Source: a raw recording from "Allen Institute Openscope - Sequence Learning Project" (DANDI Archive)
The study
Head-fixed mice on a running wheel passively watch three 2 s natural movie clips (A, B, C) while several visual cortical areas are imaged by two-photon microscopy, to ask whether neurons come to predict a trained sequence.

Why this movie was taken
It is one of many recordings, not chosen for its content. Mouse 695164 (male, 139 days, Cux2-CreERT2;Camk2a-tTA;Ai93) is 56 min into its first recorded A-B-C training session, in the random-order block after 500 A-B-C repeats. Anteromedial visual cortex (AM), 177 µm deep; GCaMP6f in upper-layer excitatory neurons brightens on firing. Left: fluorescence, fixed contrast. Right: dF/F against each pixel's clip median, 0% black to +36% white; flickering speckle is noise. 142 frames, 0-59.32 s, about 0.42 s apart, each averaging 4 raw frames, so fast events are blurred; smoothed, motion-corrected by the authors, bleaching uncorrected. Pixel 1.2 µm. Onsets (s): grey 0.8, C 2.8, A 4.8, grey 6.8, 8.8, A 10.8, C 12.8, 14.8, B 16.8, 18.8, grey 20.8, 22.8, C 24.8, B 26.8, 28.8, grey 30.8, C 32.8, A 34.8, 36.8, C 38.8, 40.8, 42.8, A 44.8, grey 46.8, B 48.8, C 50.8, grey 52.8, 54.8, A 56.8, 58.8. Mean running: 6 cm/s at 18-21 s, 1 at 21-24 s, 12-21 from 48 s, otherwise 0.

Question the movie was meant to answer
Which cells, if any, change brightness, when, and is this related to clips, grey screen or running?

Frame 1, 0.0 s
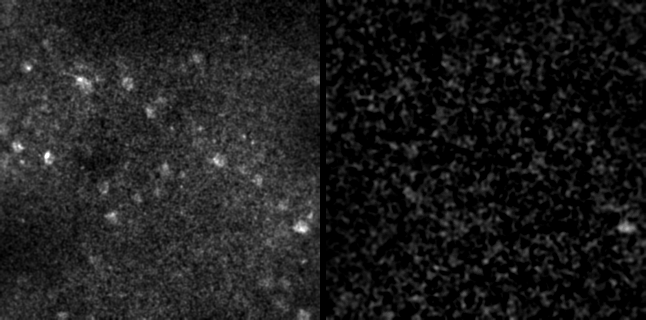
The tissue is layer 2/3 of AM, a higher visual area of mouse cortex, where excitatory neurons combine input from primary visual cortex and other areas with signals about running and arousal. When one of these neurons fires, voltage-gated channels admit calcium, which binds GCaMP6f and makes the cell brighter. The indicator dims over hundreds of milliseconds as calcium is pumped out, so it reports bursts better than single spikes; in this mouse line most lone spikes escape detection (PMC8060029). In other studies, upper-layer firing is sparse, so most cells should be quiet at any moment. After 500 A-B-C repeats, the random order tests whether cells follow the clip itself, its expected place in the sequence, grey screen or movement.

At the start the mouse is still, and the network is mostly silent. About a score of somata stand out from diffuse neuropil, one with a short process, but resting brightness also reflects indicator level and focus, so a bright cell need not be firing. Only one soma, near the edge of the field, is clearly above its own median in dF/F, so it probably fired just before or as the recording began. A faint streak beside it could be its dendrite or noise. Clip B has been on screen for 1.2 s, so the spikes probably fell within B, but one event cannot show that B caused them.

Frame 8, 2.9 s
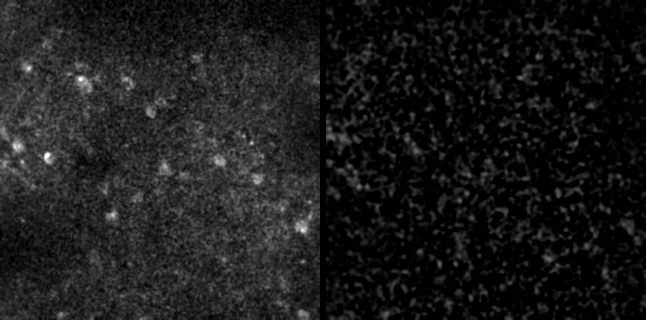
The network stays sparse as clip B gives way to grey screen: one further neuron fires, then activity falls away. At 0.4 s a soma well inside the field brightens sharply, has mostly faded by 0.8 s and is back in the noise by 1.3 s. That fast rise and fall fits a brief spike burst followed by calcium extrusion. It fires 1.6 s into B and before the grey onset at 0.8 s, so the grey screen cannot have caused it; it could be a response to a late feature of B or spontaneous firing.

The edge soma does not simply fade. It dips, re-brightens at 1.3 s and then declines to about 2.5 s, so it probably fired a few more spikes about 0.5 s into grey. No other soma clearly switches on during grey, and the mouse is still.

At 2.9 s, thin processes near the opposite edge brighten weakly in both fluorescence and dF/F. They are lines, not round bodies, so they are probably dendrites of a neuron outside the field or plane. Clip C began only 0.1 s earlier, too close to tell an onset response from spikes late in grey.

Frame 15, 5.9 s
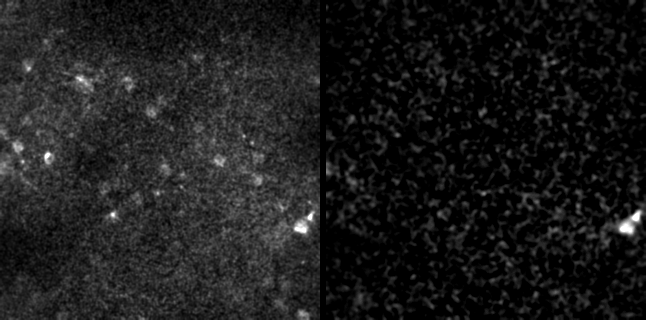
Clip C draws no strong response from any visible soma across its 2 s; the weak dendritic signal at its start is gone by 3.4 s. One neuron then fires strongly during clip A: the edge soma, probably the one active at the start, is at baseline at 5.5 s and beyond the top of the dF/F scale by 5.9 s. A jump that large within one frame probably reflects a burst of several spikes. A smaller, elongated structure touching it brightens at the same time. It could be the cell's proximal dendrite, filled with calcium by back-propagating spikes, or a second neuron cut off by the field edge.

At the opposite edge, another cut-off cell also rises, but weakly, at 5.0 and 5.9 s. Its signal is small enough to be only a few spikes.

The mouse is still, so running cannot explain either. Both are clearest about 1 s after A began, too late for a simple onset response, so they could follow a later feature of the clip or be spontaneous. This A also followed C, as in training. Later A clips, some after C and some after grey, can separate these.

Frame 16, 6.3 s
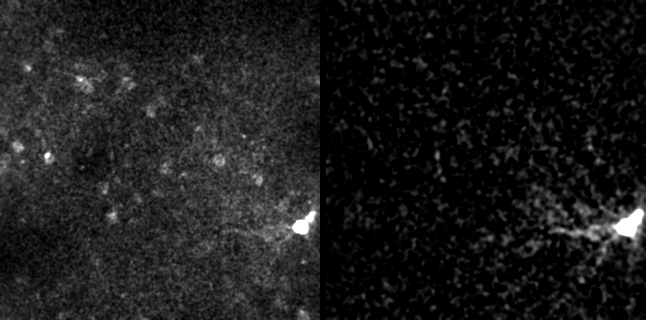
The edge neuron is still firing, and its calcium load now shows in its dendrites. At 5.9 s only the soma and the neighbouring elongated structure stood out; by 6.3 s both are brighter and merged. One long thin process runs from the soma into the field, a shorter one leaves obliquely, and a faint haze surrounds them. Spikes probably back-propagate into the dendrites and open calcium channels there. That takes milliseconds, so the 0.4 s delay is not the signal spreading: more likely further spikes raised dendritic calcium above the noise. The haze could be thin or out-of-focus branches, active neuropil or scattered light.

Dendrites lighting up with the soma favour real spiking over a focus shift, as the other resting somata hold steady. They make it more likely that the elongated structure is a thick dendrite, though saturation hides any boundary with a second cell.

Firing has built up 1.1 to 1.5 s into clip A, with the mouse still. The weakly active cell at the opposite edge has already faded to near noise.

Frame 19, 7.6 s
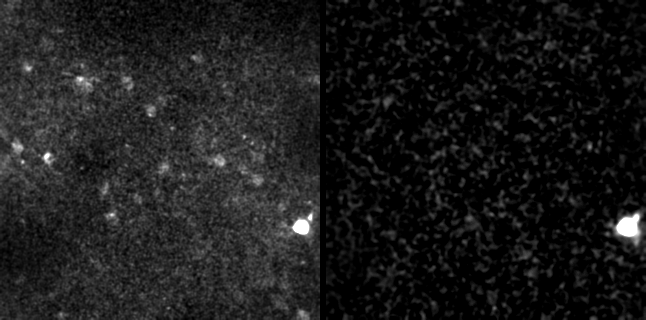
The edge neuron's firing peaks near the end of clip A and then subsides as grey begins at 6.8 s. Its dendrites are clearest at 6.7 s, when several branches fan out from the soma. They have faded by 7.2 s and are lost in the noise by 7.6 s, while the soma stays beyond the top of the scale. Thin dendrites have more membrane per volume, so they probably clear calcium faster; their weaker signal would also reach noise sooner. Soma saturation hides its decay, so some firing may continue. The elongated structure shrinks ahead of the soma, which fits a dendrite, though a second cell that stopped earlier would look similar.

A faint beaded process away from the soma is clearest at 6.7 s, with one spot persisting to 7.6 s. It could be a stretch of this cell's dendrite or another cell's axon.

Decline near A's offset is suggestive, but a burst ending by itself could coincide. No other soma responds to grey.

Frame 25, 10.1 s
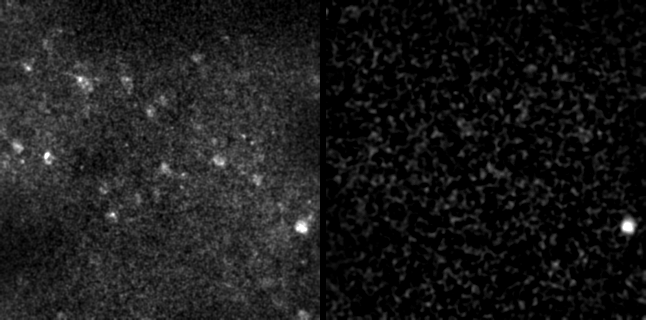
The edge neuron is clearing its calcium load through the grey period, with no sign of a new burst. The elongated structure is nearly lost from dF/F by 8.0 s and gone by 8.4 s. The saturated soma then shrinks steadily, until at 10.1 s only its core is near the top of the scale. The second grey presentation at 8.8 s does not interrupt this decline, so it evokes no detectable response.

More than 3 s after the peak, this is slow for GCaMP6f after a few spikes. A large load probably overwhelms the soma's buffers and pumps, and the indicator stays near saturation; sparse continued firing could also prolong it. The soma is beyond the display range in raw fluorescence too until about 9.7 s, so weak firing before then would be hidden.

No other soma rises above noise and the mouse is still. When A returns at 10.8 s, this cell will probably still be elevated, so only a clear re-brightening would count as a response.

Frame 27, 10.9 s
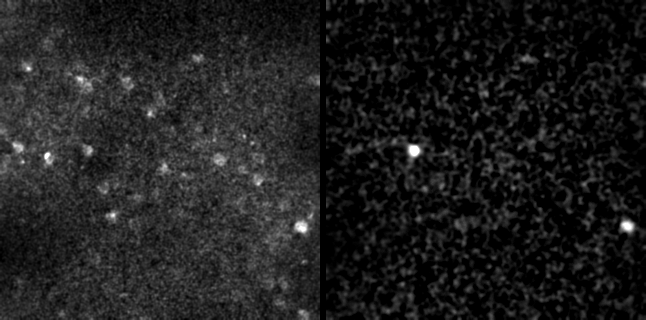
A second neuron, well inside the field, fires as the grey period gives way to clip A. Its soma is in the noise at 10.5 s and beyond the top of the dF/F scale at 10.9 s, which probably reflects a burst of several spikes. It is hard to pick out at rest, so cells that look absent may only be silent. A faint tail beside it could be a proximal dendrite, but is close to noise.

A began at 10.8 s, so visual delay, indicator rise and frame averaging make the timing tight: this could be a fast onset response, or spiking that began late in grey. No such response followed the earlier A onset at 4.8 s, which came after C. Contrast after 4 s of grey, or chance, could explain the difference. The mouse is still.

The edge neuron remains elevated without a clear re-brightening, but its own burst came about 1 s into A, so this repeat is not yet tested.

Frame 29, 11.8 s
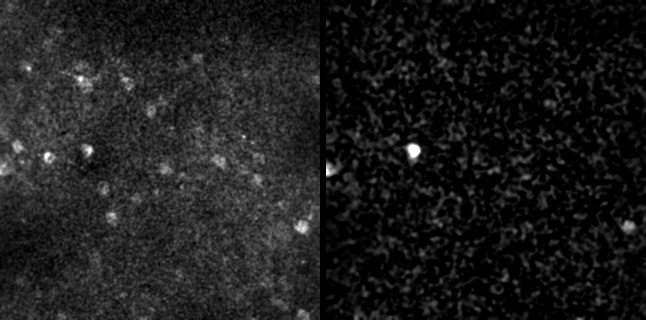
The second neuron keeps firing into clip A: its saturated soma stays bright at 11.4 and 11.8 s, and it now brightens clearly in raw fluorescence. Calcium from a single brief burst should already be falling by then, so spikes probably continued for most of the clip's first second. That leaves open whether A started the firing or only coincided with it. The faint tail noted at 10.9 s does not strengthen as the soma does, so it was probably noise.

A third cell, cut off by the field edge opposite the first edge neuron, rises weakly at 11.4 s and strongly by 11.8 s. The tissue holds its place to within half a micrometre, so this is firing, not a cell sliding into view. The same cell rose weakly about 1 s into the earlier A, which followed C; this A follows grey. A response to a feature of the clip is therefore becoming plausible, with a gain that varies between repeats.

The first edge neuron continues to clear calcium. At 11.8 s, 1.0 s into A, it has not re-fired; its earlier burst appeared at 1.1 s, so the next frame is the real test. The mouse is still.

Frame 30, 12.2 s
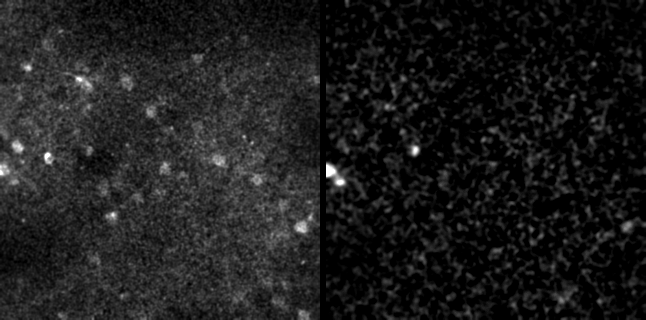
The third cell, cut off by the field edge, now dominates: its visible part reaches the top of the dF/F scale at 12.2 s, about 1.4 s into A. It also brightens in raw fluorescence, so it is probably still firing. A compact structure just inside it, at noise level at 11.8 s, lights up too; it could be a proximal dendrite or a neighbouring soma. The cell's weak rise in the earlier A also came about 1 s in, so this second, larger one supports a response to a late part of the clip.

The second neuron has largely stopped: its soma shrinks to a small core in dF/F and loses more than half its extra fluorescence in 0.4 s. That is far faster than the first edge neuron's tail. Resting somata keep their brightness, so a smaller calcium load, cleared sooner, is the likeliest reason.

The first edge neuron keeps fading and does not re-fire, although its earlier burst was strong by this point. Clip A alone is therefore not enough to drive that cell reliably; the preceding clip, adaptation or chance could explain the difference. The mouse is still.

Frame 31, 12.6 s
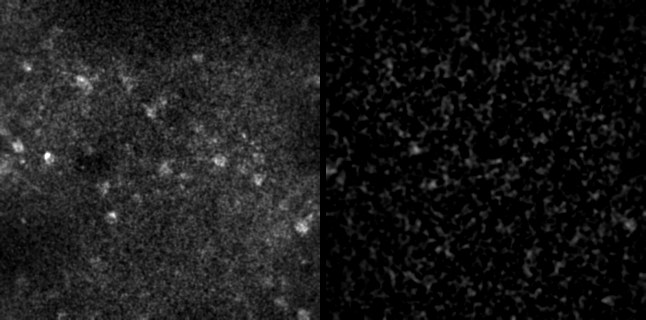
The three recently active cells are clearing calcium together as clip A ends. The third cell and the compact structure beside it fall to near noise: the cell loses about four fifths of its extra fluorescence in 0.4 s, so its burst must have stopped soon after 12.2 s. That is quick, but it suits GCaMP6f after a short burst, when buffers and pumps are not overwhelmed. The second neuron halves again and leaves only a faint trace, and the first edge neuron is a weak remnant of its long tail.

Resting somata elsewhere keep their brightness and sharpness, which argues that the cells stopped firing and not that the tissue moved out of the imaging plane; a shift of a micrometre or two cannot be excluded.

A common end to firing could reflect the closing part of the clip withdrawing its drive. However, the three cells peaked at different times, so separate bursts that happen to have ended by now fit as well. Clip A has 0.2 s left, the mouse is still, and nothing new has fired.

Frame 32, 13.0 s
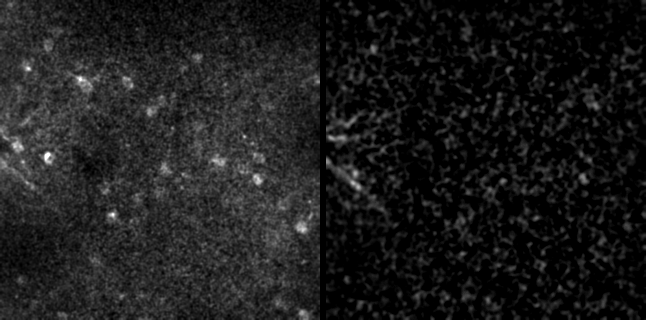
Dendrites of what is probably a single neuron light up together. At least three processes enter from the edge that cuts off the third cell, and they fan out as if from a soma just outside the field. They also show in raw fluorescence, while a resting soma lying among them stays at baseline, so this looks like calcium from one cell's back-propagating spikes, not a general rise in neuropil. A bright spot beside the longest branch could be a side branch or another cell's process.

Clip C began 0.2 s earlier. A fast onset response would just fit, but spikes late in A would also. The same pattern of processes was weakly lit 0.1 s into the earlier C, which followed grey, so a link to C's onset is worth considering. The third cell is almost back to baseline and these branches were not lit in this pattern while it was brightest, so they probably belong to another neuron, although they run close to it. The rest of the tissue holds steady, which makes movement an unlikely cause. The mouse is not running.

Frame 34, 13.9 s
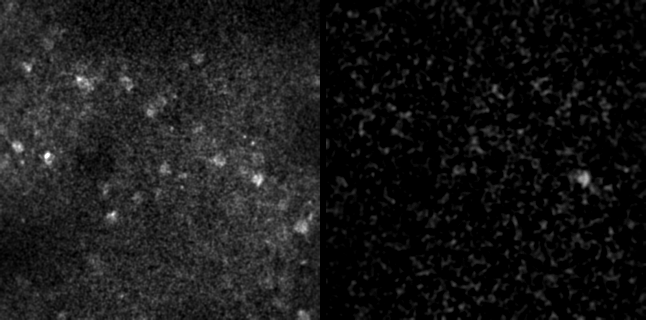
The edge dendrites lose their signal within 0.4 s: at 13.5 s only a faint trace of the lower branch remains, and by 13.9 s it is gone. Thin processes have much membrane for their volume, so they probably clear calcium rapidly after a brief burst. The third cell stays at baseline after A has ended, so its calcium is cleared.

A soma in the other half of the field then brightens moderately, about 1.1 s into clip C. It is visible at rest, rises weakly at 13.0 s, is near noise at 13.5 s, and by 13.9 s stands out in both dF/F and raw fluorescence. Two small groups of spikes are the likeliest cause, as the surrounding somata hold steady. Its signal during the earlier C was barely above noise, and the mouse is still, so neither a reliable clip response nor running is supported for this cell.

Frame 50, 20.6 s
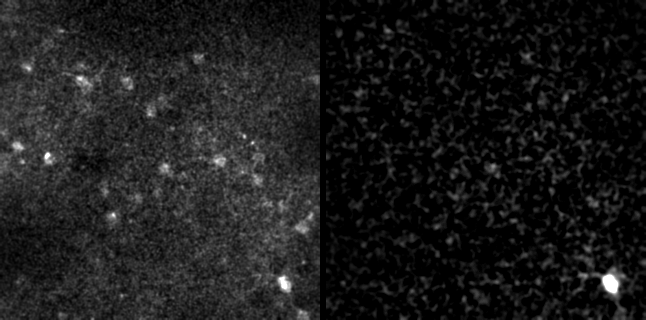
Firing stays sparse and passes between cells, with the strongest bursts coming during the second B clip, while the mouse runs slowly. The soma active at 13.9 s has cleared by 15.1 s. Another, in the opposite half of the field, is then moderately active 0.3 s into the second C and back in the noise by 15.6 s; it was silent early in the C just before, so C alone does not drive it.

The first B (16.8 s) draws only a weak rise in one soma at 17.2 to 17.7 s. At 18.9 s, just after B repeats, the second neuron fires again: it is saturated at 18.9 and 19.4 s and near noise by 19.8 s. As at 10.9 s, its burst appears as a clip begins, here B instead of A, so a change on the screen could trigger it, though it ignored most other onsets. By 20.2 s a corner soma, distinct from the first edge neuron, fires; it is saturated by 20.6 s with a short process lit beside it, which favours real spiking.

In other studies running increases the visual responses of V1 pyramidal neurons (PMC5030095). Here B and running overlap, and most cells stay silent, so neither cause is separable.

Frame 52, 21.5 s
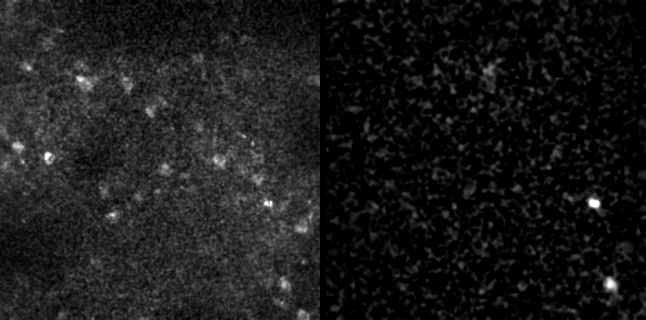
One neuron's burst subsides as another's takes over, around the change from clip B to grey (20.8 s) and as running slows. The corner soma is clearing calcium: its side process is lost in the noise by 21.0 s, and by 21.5 s only a small core stays near the top of the dF/F scale. That is faster than the first edge neuron's tail, so its calcium load was probably smaller.

A compact body a few somata away, probably a small soma or one cut near its edge, is already faintly raised at 20.6 s, saturates at 21.0 s and broadens slightly by 21.5 s, also brightening in raw fluorescence. Resting cells stay similar, so continued spiking explains this and a focus shift does not. Because the rise begins 0.2 s before grey, the grey screen probably did not start the firing, although the end of B or the slowing of the wheel could have added to it. Earlier grey onsets drew no response from this cell. A diffuse patch elsewhere is just emerging from noise at 21.5 s.

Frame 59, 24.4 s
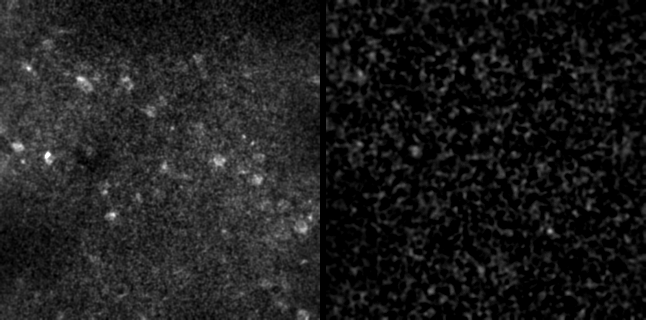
The two neurons that fired around the end of clip B clear their calcium, and grey holds no sustained activity. The corner soma is weak by 21.9 s and gone by 22.3 s. The compact body stays saturated at 21.9 s, shrinks, and is lost in the noise by 23.6 s. That steady fall fits calcium extrusion after firing that stopped early in grey.

Meanwhile the diffuse patch, with no obvious resting soma in it, is brightest at 21.9 to 22.3 s, when it shows a small core with faint radiating branches, and it fades after 22.7 s. It is probably a dendritic cluster or a neuron just out of the plane.

The brightest resting soma then fires: it brightens at 23.1 s, peaks at 23.6 s, is a dim ring in dF/F at 24.0 s and is lost by 24.4 s. A brief burst is likely, and the ring fits indicator excluded from the nucleus. The rise appears 0.3 s into the second grey presentation, early enough for a response to the screen, but nothing changes visually between one grey and the next, and earlier grey drew no response from it. The mouse is barely moving, so spontaneous firing fits best.

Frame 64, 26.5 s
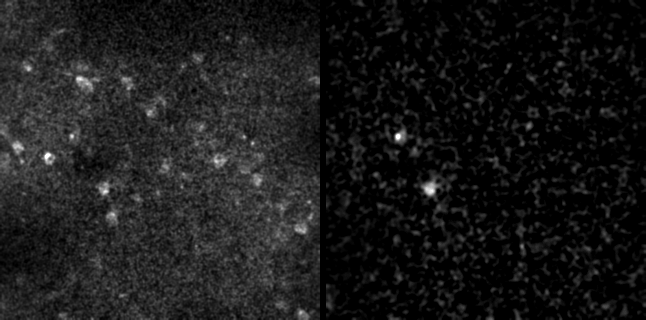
Several neurons fire one after another during clip C rather than together. A body hard to see at rest brightens at 24.8 s and is gone by 25.2 s; since C starts at 24.8 s, this firing probably began in grey. Thin processes at a field edge are clearest at 25.2 s, also in raw fluorescence, and fade by 25.7 s. They follow the same lines as the dendrites lit at 13.0 s and, weakly, at 2.9 s, so they are probably the same neuron's. All three came within 0.4 s of a C onset, although the C that repeated at 14.8 s did not light them.

A faint elongated structure appears at 25.7 s, saturates at 26.1 s and shrinks to a small core by 26.5 s, as after a short burst; a cell cut off by another edge is moderately bright at 25.7 to 26.1 s. Then a soma near the elongated structure, dim at rest, switches on between 26.1 and 26.5 s, also brightening in raw fluorescence. Resting cells hold steady, favouring spikes over a focus shift.

These somatic rises come about 0.9 and 1.7 s into C. Different clip features could drive them, but spontaneous firing fits too. The mouse is still.

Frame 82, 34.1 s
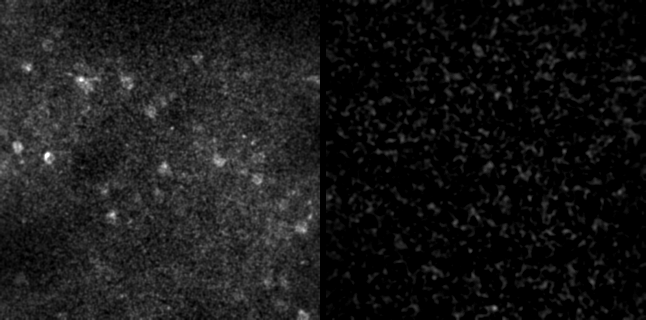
Two familiar neurons fire around the change from one B clip to the next, then this patch of AM is nearly silent through grey and into C. The two structures active late in C clear first: by 27.3 s the soma is lost and the elongated structure is weak, with a small second rise at 27.8 s. The compact body that fired at 21.0 s is raised again at 28.2 s and saturated at 28.6 s, before the second B begins, so that onset did not start it. The second neuron is at baseline at 28.6 s and saturated at 29.0 s, 0.2 s into the second B. Its three strong bursts so far all appear within 0.2 s of a clip onset (A once, B twice), which suggests, without proving, a response to a change of clip.

Both are near noise by 29.9 s while resting cells hold steady, so they were short bursts followed by calcium extrusion. A faint corner haze with a streak at 30.3 s could be active dendrites.

The mouse is still, so bursts around B do not require running. In the C at 32.8 s, one resting soma flashes at 33.6 s, 0.8 s in, and is gone by 34.1 s, as after a few spikes.

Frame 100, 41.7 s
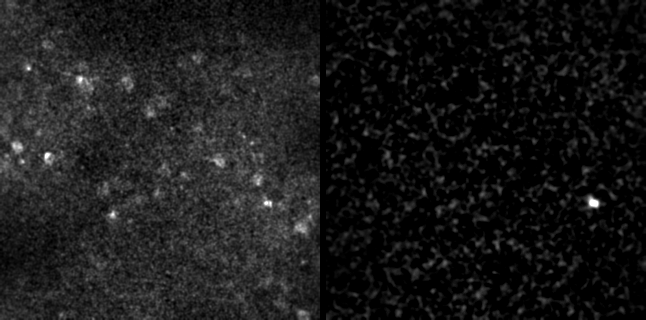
The third cell, at the field edge, responds to both A clips of this stretch. After A starts at 34.8 s it rises moderately at 34.9 to 35.8 s; after A repeats it is bright at 37.9 and 38.3 s, 1.1 to 1.5 s in, and gone by 38.7 s. It rose in both earlier A clips too, always within the clip and strongest about 1 s or more in for most, and it has answered no B, C or grey. The tissue holds its place, so a selective response to a feature of A, with variable gain, is now the likeliest reading. A has followed C, grey and another A, so no particular predecessor is needed. In V1, natural movies evoke such sparse, well-timed episodes (PMC8397750).

The compact body fires in two separate bursts. It climbs from 34.5 s, peaks at 35.8 s in A, leaves a remnant to 37.4 s and stays silent through the first C of the next run. It then climbs from 40.8 s and is saturated at 41.2 and 41.7 s, in the second C. With its bursts at 21.0 and 28.6 s, this cell has fired about every 6 to 8 s across different stimuli, which argues against selectivity for a clip. The mouse is still.

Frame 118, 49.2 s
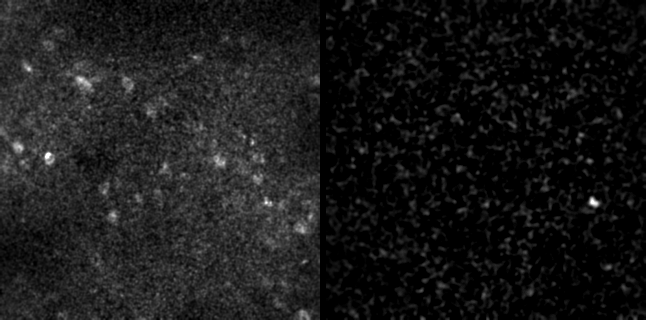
The compact body clears its last burst, the third cell answers clip A again, and then the compact body is reactivated as grey gives way to clip B. The body fades through 42.9 s to noise by 43.3 s, consistent with calcium extrusion. The third cell then rises weakly between 45.0 and 46.3 s, peaking at 45.9 s, 1.1 s into A, although this A follows C. A resting soma near the opposite end of the same edge rises slightly at 45.4 s. The compact body is silent in this A, although it fired in an earlier one.

The compact body starts to rise between 47.5 and 48.0 s in grey, is saturated at 48.4 s, peaks at 48.8 s as B begins, and is already falling at 49.2 s. B therefore did not start this burst and added little to it. Running begins at about this time and arousal might contribute, but the body also burst when the mouse was still, at similar intervals of 6 to 7 s, so slow intrinsic or network rhythm is as good a guess. Resting somata keep their brightness and position, so movement of the tissue is not the cause. Most cells stay quiet despite running.

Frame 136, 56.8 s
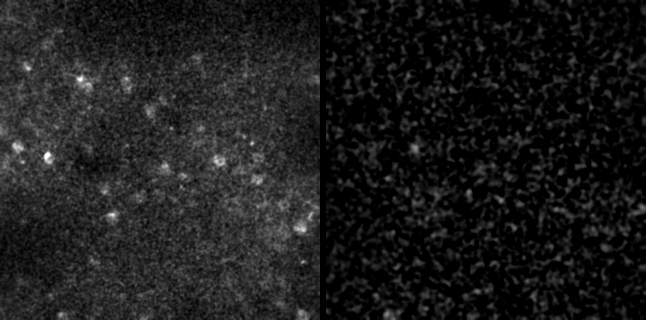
Sustained running does not hold this patch of AM in an active state: single neurons still take turns in short bursts. The compact body clears its calcium by 50.5 s, late in B. It climbs again from 52.2 s and is saturated by 52.6 s, 1.8 s into C and before grey begins at 52.8 s, so grey did not start it. It stays high to 53.9 s and is lost by 55.1 s, as calcium is pumped out. This is its sixth burst, and the stimulus has differed between them.

Other cells fire in between. A resting soma brightens moderately at 50.5 s. A cell cut off by one edge is strongly bright at 51.7 s, 0.9 s into C, the same cell and delay as in the C at 24.8 s, though it ignored the C clips between. The corner soma fires for the second time at 52.2 to 52.6 s; both of its bursts fall while the mouse runs, too few to link it to running. A structure at another edge flashes at 52.6 s.

During the grey that follows, the first edge neuron is weakly raised from 54.3 s, clearest near 56 s, so it is firing a few spikes with no clip on screen. Resting tissue is as stable as when the mouse stood still. A is only just starting at 56.8 s.

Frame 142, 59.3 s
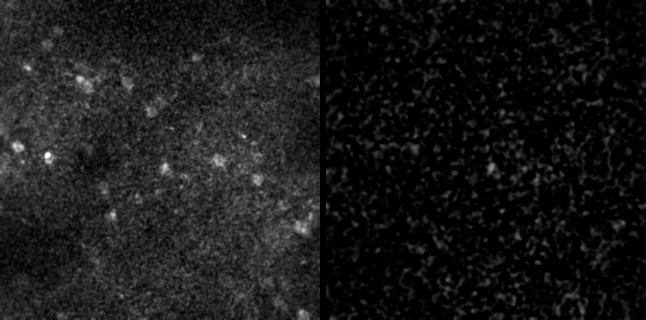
Several neurons brighten as clip A follows grey, the nearest this stretch comes to a shared onset response. At 57.2 s, 0.4 s into A, a resting soma near the field edge is saturated and bright in raw fluorescence, the second neuron is raised, and a mid-field resting soma begins to rise. Visual input after 4 s of grey could trigger this. The second neuron is already faint at 56.8 s, as A begins, so its start is hard to place, but this is the fourth time it has brightened at a clip onset.

The third cell rises weakly too, at 57.2 to 58.1 s, 0.4 to 1.3 s into A. It has now risen in every complete A of the recording, six of six, after C, grey or another A and both at rest and during running, and in no B, C or grey.

The edge soma is back in the noise by 57.6 s, so its burst was brief; surrounding tissue holds steady despite running. The mid-field soma peaks at 57.6 s, then stays weakly raised to 59.3 s, probably with modest continued firing.

A repeats at 58.8 s without re-firing the edge soma by 59.3 s. The second neuron's faint return at 58.9 s is probably too early to be a visual response. The recording ends before the third cell's usual time.

